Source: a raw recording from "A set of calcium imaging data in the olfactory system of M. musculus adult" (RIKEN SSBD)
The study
In vivo two-photon GCaMP imaging of the adult mouse olfactory system, from sensory neurons to mitral/tufted cells, comparing activity during nasal airflow and during odors at several dilutions.

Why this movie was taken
It is one of many odor trials, not chosen for its content. The mouse is tracheotomized, with artificial sniffing at one cycle per 0.6 s (inferred). Mitral/tufted cells of the olfactory bulb express GCaMP3 (brighter when calcium rises); the structures are inferred to be their dendrites in glomeruli. Odor: valeraldehyde 1:100 (inferred from the label 'Var100'), for 12 s. Onset was not recorded; about 55 s is inferred from sampled trials of this series. Both panels show the same 294 x 24 µm strip. Top: gray fluorescence, lightly smoothed. Bottom: dF/F against the mean of 48-53 s, 4 µm blur: black no change, red +30%, yellow +80%, white +150% or more, blue -25%, cyan -50%. 304 frames, 0.092 s apart, each the mean of 3 scans, cover 48.0-75.9 s of an 81 s recording. Detector offset is not subtracted; motion and bleaching are not corrected.

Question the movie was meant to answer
Does calcium in this strip change around the odor exposure or with the sniff cycle, and if so where and when?

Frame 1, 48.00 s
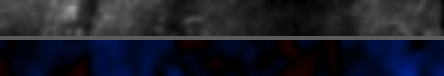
The strip probably crosses the glomerular layer of the olfactory bulb, where mitral and tufted cells spread their apical dendrites into glomeruli. From other work, each glomerulus collects axons of sensory neurons sharing one odorant receptor. Those axons release glutamate onto the tufts, while periglomerular and other local interneurons limit the excitation. Depolarized dendrites admit calcium through voltage-gated channels and NMDA receptors, and GCaMP3 reports the rise, smoothed by its slow kinetics. Artificial sniffing can drive this circuit without odor, since airflow itself excites some sensory neurons mechanically. Valeraldehyde, expected near 55 s, should add drive only to glomeruli whose receptors bind it, and may suppress others through lateral inhibition.

GCaMP3 is brighter in two broad neuropil regions near the ends of the strip, separated by a dim stretch that may hold less labelled dendrite, or vessels and cell bodies. The dendrites are near rest: fluorescence sits slightly below the 48–53 s mean over much of the strip, most clearly in the two brighter regions, with only faint scattered rises in the dim tissue that noise could explain. The dip in the brighter neuropil could be a trough of sniff-coupled or spontaneous activity, or slight tissue movement; one frame cannot separate these.

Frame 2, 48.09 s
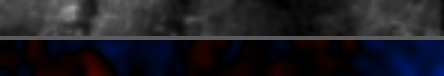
The dendrites still show no clear calcium event, and the odor is not expected for about another 7 s. The neuropil near the far end of the strip stays slightly below its baseline mean, so the dip there has now lasted two frames, while the other bright region has drifted partly back toward its mean. The clearest rise is a small slanted patch, about 7% above its mean, along the dark cleft beside the brightest spot. The tissue around the cleft is displaced by only about 0.2 µm, but fluorescence climbs so steeply at this edge that such a shift, from heartbeat or brain pulsation, could account for several percent. It is therefore more likely slight movement than calcium entry into a dendrite.

The partial recovery could be the start of a sniff-driven rise, but 0.09 s is only about a sixth of a cycle, GCaMP3 is slow, and the change is no larger than flicker. A true sniff response should return every 0.6 s in the same neuropil.

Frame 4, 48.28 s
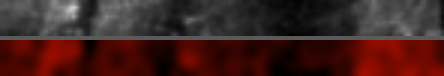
Calcium is probably rising in mitral and tufted cell dendrites in both bright neuropil regions, without odor. The neuropil around the brightest spot reaches about 15% above its mean, and the far-end region goes from below its mean to about 15-17% above it. A small patch at the fine bright process between them also rises, while the cleft and much of the dimmest tissue stay near baseline. The partial recovery noted earlier now looks like the start of this rise.

Airflow is a plausible cause: a puff could excite mechanosensitive sensory neurons, whose glutamate depolarizes the tufts and opens calcium channels. Both regions pass half of their rise within about 0.05 s of each other, less than one frame, so this cycle gives no good evidence that different glomeruli respond at different sniff phases. The broad rise does not follow edges, which argues against a sideways shift. A small focus change remains possible, since uncorrected detector offset would mute it in dim tissue. Recurrence near 48.9 s would favour sniff coupling, though pulsation can also repeat.

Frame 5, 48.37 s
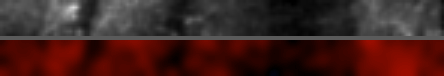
The dendrites hold the calcium rise for a second frame, before any expected odor, so it is less likely to be single-frame noise. The far-end neuropil stays about 15% above its mean, while the neuropil around the brightest spot eases slightly. Across the dark cleft, the neighbouring neuropil brightens modestly toward the dim middle. The darkest tissue remains near baseline, so the increase still favours regions rich in labelled dendrite, although uncorrected detector offset would also hide a rise in dim tissue.

A short plateau fits a brief burst of glutamate-driven calcium entry, since GCaMP3 fluorescence decays over about 0.2 s in beating heart cells (PMC4630588) and would outlast the input. Airflow remains a probable but untested source. The patch at the fine bright process weakens by only a few percent, too little to tell a local dendritic event from noise. The gain beside the cleft could be a later-responding glomerulus, but a change this small and so close to an edge could also be tissue shift.

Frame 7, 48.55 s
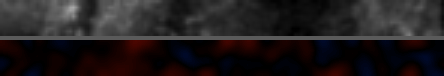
The dendrites have lost the calcium rise. The far-end neuropil falls from about 15% above its mean to its mean within two frames, roughly half of the drop coming in each, and the neuropil around the brightest spot follows. Only the neuropil across the dark cleft stays faintly raised, too weakly to call a later-responding glomerulus.

A low start, a peak near 48.3-48.4 s and a return by 48.55 s would fit one 0.6 s sniff cycle: glutamate release stops as airflow ends, calcium channels close, and pumps and exchangers clear the dendrites. GCaMP3 can follow such a swing, blunted: in beating heart cells it rises in about 60 ms and decays in about 220 ms (PMC4630588), so the speed of the fall alone does not argue against calcium. A focus shift from pulsation, or from pressure of the artificial sniff itself, could still contribute, so matching the sniff period alone would not prove neural drive. Different timing or amplitude between glomeruli, repeated over cycles, would be stronger evidence.

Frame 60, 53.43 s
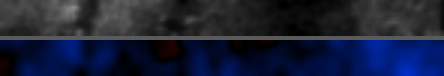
The dendrites have not left their pre-odor state, but their signal rises and falls once per sniff. Since 48.55 s the far-end neuropil has peaked eight times, about 0.6 s apart, each time roughly 6-16% above its mean. The current frame is a trough, with the far end about 13% below its mean; a similar trough came 0.55 s earlier, and between them it reached about 9% above its mean near 53.1 s. So regular a rhythm, at the period of the artificial sniff, makes sniff-coupled fluorescence likely, although no airflow trace confirms it.

Airflow-driven glutamate release could raise dendritic calcium this way. Tissue displacement stays within a few tenths of a micrometre and does not follow the rhythm. The curved far-end process gains only about 3% contrast at the peaks, so a focus change is at most a small part. In the last cycle the dim middle swings too, slightly ahead of the far end, while neuropil around the brightest spot barely exceeds its mean; over many cycles the regions peak within about 0.05 s of each other.

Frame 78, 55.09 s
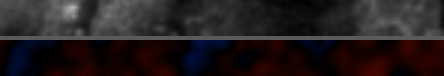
The mitral and tufted cell dendrites have completed another sniff-period swing, with no sign of added odor drive. The far-end neuropil climbs from about 10% below its mean near 54.63 s to about 15-17% above it near 54.91 s, then eases to slightly above its mean in the current frame. This peak falls three 0.6 s cycles after the one near 53.1 s and is no larger than the first peaks of the movie, so airflow-coupled fluorescence explains it without odor. The inferred onset is only just reached, and sensory transduction usually adds a delay.

The far end rises first and most here; the neuropil around the brightest spot and the dim middle follow within about 0.1 s and more weakly. Regional order has changed between cycles, which weakens my suggestion of fixed sniff phases for different glomeruli. Airflow-driven calcium entry is the likelier source, because fine structures keep nearly the same contrast from trough to peak, although a small focus change cannot be excluded. A valeraldehyde response should outlast this cycle or build over successive sniffs.

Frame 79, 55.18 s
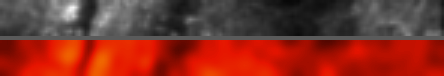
The mitral and tufted cell dendrites probably begin their valeraldehyde response here. Within one frame the signal climbs from near its mean to roughly 30-50% above it in the neuropil on both sides of the dark cleft, and to about 25-40% in the tissue toward the middle. This exceeds the earlier swings and comes about 0.27 s after the last sniff-period peak, when the signal should be falling. The far end, which led the last swing, gains least, at about 20-25% above its mean.

Odor-bound receptors would drive sensory axons to release glutamate, depolarizing tufts and admitting calcium. A strong dose can recruit many glomeruli, and out-of-focus neuropil could spread the rise further; the small percentage gain of the darkest tissue does not exclude that, because uncorrected detector offset mutes it. The step is fast but within reach of GCaMP3, whose rise takes about 60 ms in beating heart cells (PMC4630588). The tissue is not displaced and fine structures do not sharpen, so a jolt from odor-valve switching is unlikely. Persistence beyond this sniff would favour calcium further.

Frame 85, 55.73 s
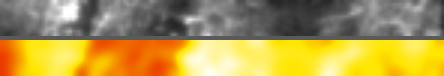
The mitral and tufted cell dendrites now carry a strong, sustained calcium response, probably to valeraldehyde. Most of the rise takes about 0.3 s, then it flattens to a plateau that still holds near the expected sniff trough. Neuropil on both sides of the first cleft was ahead at 55.18 s, but the neuropil next to the fine bright process overtakes it and climbs furthest, to roughly 120-140% above its mean. Neuropil around the brightest spot reaches about 90-100%, and the far end catches up more slowly to about 85-100%.

Between the two dark clefts, the tissue starts among the first but stalls near 50-65% by 55.37 s and sags slightly while its neighbours keep climbing. Such sharp steps in amplitude suggest separate glomeruli, with weaker receptor drive or stronger local inhibition in this one; some of its signal may be out-of-focus light from neighbours. Persistence, size and these borders confirm calcium rather than movement.

The plateau probably reflects continuing glutamate release plus slow GCaMP3 decay, possibly with some indicator saturation.

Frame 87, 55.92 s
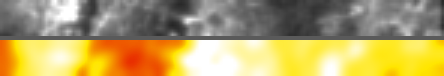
The strongly driven dendrites take on a second step of calcium while the weakly responding tissue between the clefts does not keep it, so the contrast between probable glomeruli sharpens. Neuropil next to the fine bright process climbs to about 130-150% above its mean or more, with patches at the top of the display range. Neuropil around the brightest spot averages about 120%, and the far end gains only about 10 percentage points. The plateau I described at 55.73 s was therefore a pause, and the indicator was not yet saturated there.

The step falls on the way to the next expected sniff peak, near 56.1 s, so a fresh puff of valeraldehyde probably adds glutamate release before calcium has cleared.

Between the clefts, the signal rises slightly, then its core drops from about 54% to 46%, and to 35-40% at its lowest. This neuropil is bright at rest and not displaced, so the drop exceeds noise. Local inhibition recruited by active neighbours could limit this tissue, or its sensory input may already be fading. A low held over later sniffs would favour a lasting loss of drive.

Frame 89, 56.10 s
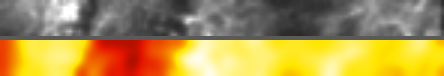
The dendrites lose some calcium signal across most of the strip, while the contrast between strongly and weakly driven neuropil widens. Tissue between the clefts falls steadily over three frames; its core drops from about 54% above its mean to about 28%, so the low I noted at 55.92 s has deepened. Neuropil next to the fine bright process eases from 130-150% to roughly 115%, that around the brightest spot from 120% to about 100%, and the far end changes least.

The second step had therefore peaked by about 55.92 s, not near 56.1 s as I expected, so the earlier sniff timing does not predict it well.

Glutamate release probably wanes between puffs while calcium is cleared, and GCaMP3 can follow a fall at this rate. The core loses about half of its response while its neighbours lose about 15% or less, so this glomerulus is losing drive faster than the shared sniff cycle explains. Local inhibition or fast adaptation of its sensory input could do this. Recovery with the next puff would fit sniff-paced drive.

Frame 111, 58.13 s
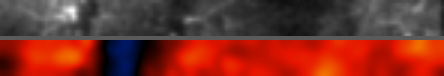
The mitral and tufted cell dendrites have lost much of their early calcium response, although valeraldehyde should still be present. Strongly driven neuropil falls from roughly 85-120% above its mean to about 25-50%. The current frame is near a sniff-period trough, but even the preceding peak, near 57.8 s, reaches only about 50-75%, so the decline is real. Neuropil next to the fine bright process loses most and no longer exceeds that around the brightest spot.

The initial burst has probably given way to a weaker, sniff-paced response through sensory adaptation, reduced glutamate release from the axons, or growing local inhibition.

Between the clefts, the core is back at its mean by about 57.3 s, barely moves at the 57.8 s peak while its neighbours gain 15-30 percentage points, and is now about 6% below its mean, no deeper than its own pre-odor troughs. It has lost its drive, and perhaps its earlier airflow rhythm too. Lateral inhibition could do this, but elsewhere suppressed calcium in these cells nearly always came with less glutamate input (PMC8059884), so reduced input is at least as likely.

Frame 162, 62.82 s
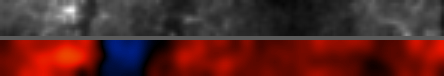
The mitral and tufted cell dendrites have split further into slowly and quickly adapting responses, about 8 s into the expected odor. Neuropil around the brightest spot averages about 50% above its mean at the sniff peak near 62.55 s, with a hot spot near 70%, down from about 73% on average at 57.8 s; it drops to about 25-30% in the troughs, so sniff-paced drive persists there. The middle neuropil, including that beside the fine bright process, now peaks at only about 30-35% and falls to about 8-20%. The far end has faded most: a patch near its curved process returns to about its mean in the troughs.

Bleaching would not spare the strongest region, so receptor adaptation, reduced glutamate release or growing inhibition probably differs between glomeruli.

Between the clefts, the core stays about 3-9% below its mean and swings by only about 5 percentage points per sniff, while the neuropil around the brightest spot swings by over 20. A shared focus movement would not spare one region so strongly. This fits odor-evoked loss of its ongoing airflow-driven activity; the residual swing may be scattered light from neighbours.

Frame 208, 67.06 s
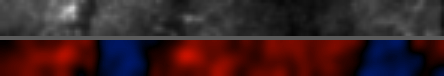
The mitral and tufted cell dendrites still follow each sniff, but their response to valeraldehyde has become weaker and patchier near the expected end of the odor. Neuropil around the brightest spot now peaks near 43% above its mean, down from about 50%, and falls to about 12-14%, so it adapts too, only more slowly. The middle neuropil keeps peaks of roughly 30-40%, strongest beside the fine bright process, which suggests its drive has levelled off.

The inner far end has lost its response, dipping to about 5% below its mean in the troughs and peaking only 5-9% above it. Those dips are no deeper than before odor, but its peaks are lower, so lost drive, added inhibition or bleaching could each explain it. Between the clefts, the core stays about 7% low even at the peak and is almost without rhythm, which fits continuing loss of its airflow-driven activity. Its neighbours pulse strongly in the same frames, so the swings are more likely sniff-paced calcium than shared focus movement.

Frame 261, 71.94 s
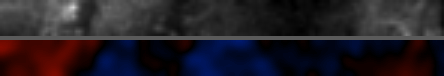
The mitral and tufted cell dendrites have passed from odor drive back to airflow-paced activity, about 5 s after valeraldehyde should have ended. The middle neuropil loses its response by about 67.4 s, then swings only from about 5% below its mean to 4% above it, close to its pre-odor rhythm, so odor-driven glutamate release has probably stopped there.

The brightest-spot neuropil and the far end behave differently. At the end of the odor one sniff cycle nearly fails: the spot manages only about 15% near 67.3 s and falls to its mean by 67.6 s. The rhythm then returns stronger, with peaks of about 52% at the spot and 22-35% at the far end by 68.6 s, above both their late-odor and pre-odor peaks. The drop to baseline argues against simple residual excitation. Release from inhibition, recovered sensory drive or odor still clearing from the nose could strengthen these later sniffs. Bleaching cannot explain the earlier far-end loss.

Between the clefts, the core stays about 5-12% low until about 70.8 s, then reaches 5% above its mean at the 71.6 s peak, so its airflow rhythm is returning.

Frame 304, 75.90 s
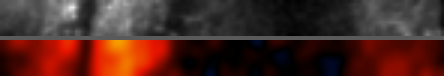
The mitral and tufted cell dendrites between the clefts have switched from suppression to strong sniff-paced activity, about 9 s after valeraldehyde should have ended. The change builds sniff by sniff: the core's peaks grow from about 22% above its mean at 72.2 s to 32% at 74.1 s, 43% at 75.3 s and 47% in the current frame, up to 60% at its hottest, while its troughs rise from slightly below the mean to about 15%. Over the same sniffs the peaks fade around the brightest spot, from about 40% to 22-26%, and at the far end, from about 30% to 12-17%. The activity stops sharply at the cleft beside the brightest spot and tails off toward the other cleft, so it probably belongs to one glomerulus about 50 µm across in this strip; the middle neuropil barely exceeds its mean.

At 71.94 s I saw only lifting suppression; this is a late overshoot, larger than any pre-odor swing. It shows that these dendrites can respond strongly to airflow, but not whether inhibition or lost sensory input had silenced them. Release from inhibition, recovering or enhanced sensory input, or slow spontaneous excitation could all build up this way. Focus movement would not raise one region while its neighbours fade.

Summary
Mitral and tufted cell dendrites take glutamate from sensory axons, while local interneurons limit their excitation; GCaMP3 reports the resulting calcium. Before odor, the strip swung by about 17% or less around its mean, once per 0.6 s sniff, probably from airflow drive. Near 55.2 s, a probable valeraldehyde response began almost everywhere, reaching about 130-150% beside the fine bright process by 55.92 s. By 58.13 s it had fallen to about 25-50% in strongly driven neuropil, through adaptation or inhibition, and continued as one pulse per sniff. Tissue between the dark clefts rose briefly, returned to its mean by about 57.3 s, then lost most of its rhythm and stayed about 3-12% low until about 70.8 s. In the middle neuropil, the response ended near 67.2 s, about 12 s after onset, matching the odor's expected length. After one nearly failed cycle, the brightest-spot neuropil and the far end resumed sniff-paced peaks larger than before odor. From 72 s the tissue between the clefts pulsed ever more strongly, to about 47% (60% at its hottest) by 75.90 s, while those two regions faded.

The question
Yes, for this strip. Calcium rises at about 55.2 s and the middle neuropil's response ends at about 67.2 s; three other repeats of the same strip start at 54.9-55.2 s and end within about 0.3 s of this time. Valeraldehyde is therefore the probable cause, though there is no blank trial. A 0.60 s rhythm runs through the whole movie in nearly all regions, clearest at the far end before odor and around the brightest spot during it. No airflow trace was recorded, and a small focus change cannot be excluded. But sideways movement is a few tenths of a micrometre and mostly unrelated to the signal. The rhythm also weakens in one region while it grows in its neighbour, so shared movement cannot be its main source. Percentages in dim tissue are underestimates, because detector offset was not removed.

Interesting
1. Dendrites between the clefts rise, fall silent, then overshoot. In the first two repeats their rest level was lower and almost without rhythm, and odor did not push them clearly below it during exposure; in the third (this one) and fourth it did. Their level late in the odor was nearly the same in all four. The dip is thus probably loss of ongoing airflow-driven activity. The late overshoot was absent in repeat one, appeared late in two, and was larger in three and four, which suggests a change building across trials. I am confident of the sequence, less of the cause: inhibition is possible, but suppressed calcium elsewhere nearly always came with reduced glutamate input (PMC8059884). Glutamate imaging, blank trials and local GABA receptor block would separate them.

2. Neighbouring neuropil adapts differently: at 62.55 s tissue around the brightest spot still peaks near 50% on average, while the inner far end has almost lost its response but pulses strongly after odor. Recovery argues against bleaching. Adaptation in the sensory neurons, shown for longer exposures in mice (PMC4585128), or inhibition could differ between glomeruli. A dilution series and paired axon-dendrite imaging would test this.

3. After odor, the brightest spot and far end answer each sniff more strongly than before it, in all four repeats, while the middle returns to its pre-odor rhythm. Because the spot first drops to its mean here, simple residual excitation is unlikely. Odor lingering in the nose, recovered sensory drive or release from inhibition are all plausible. An airflow and odor-concentration trace would separate lingering odor from circuit change.

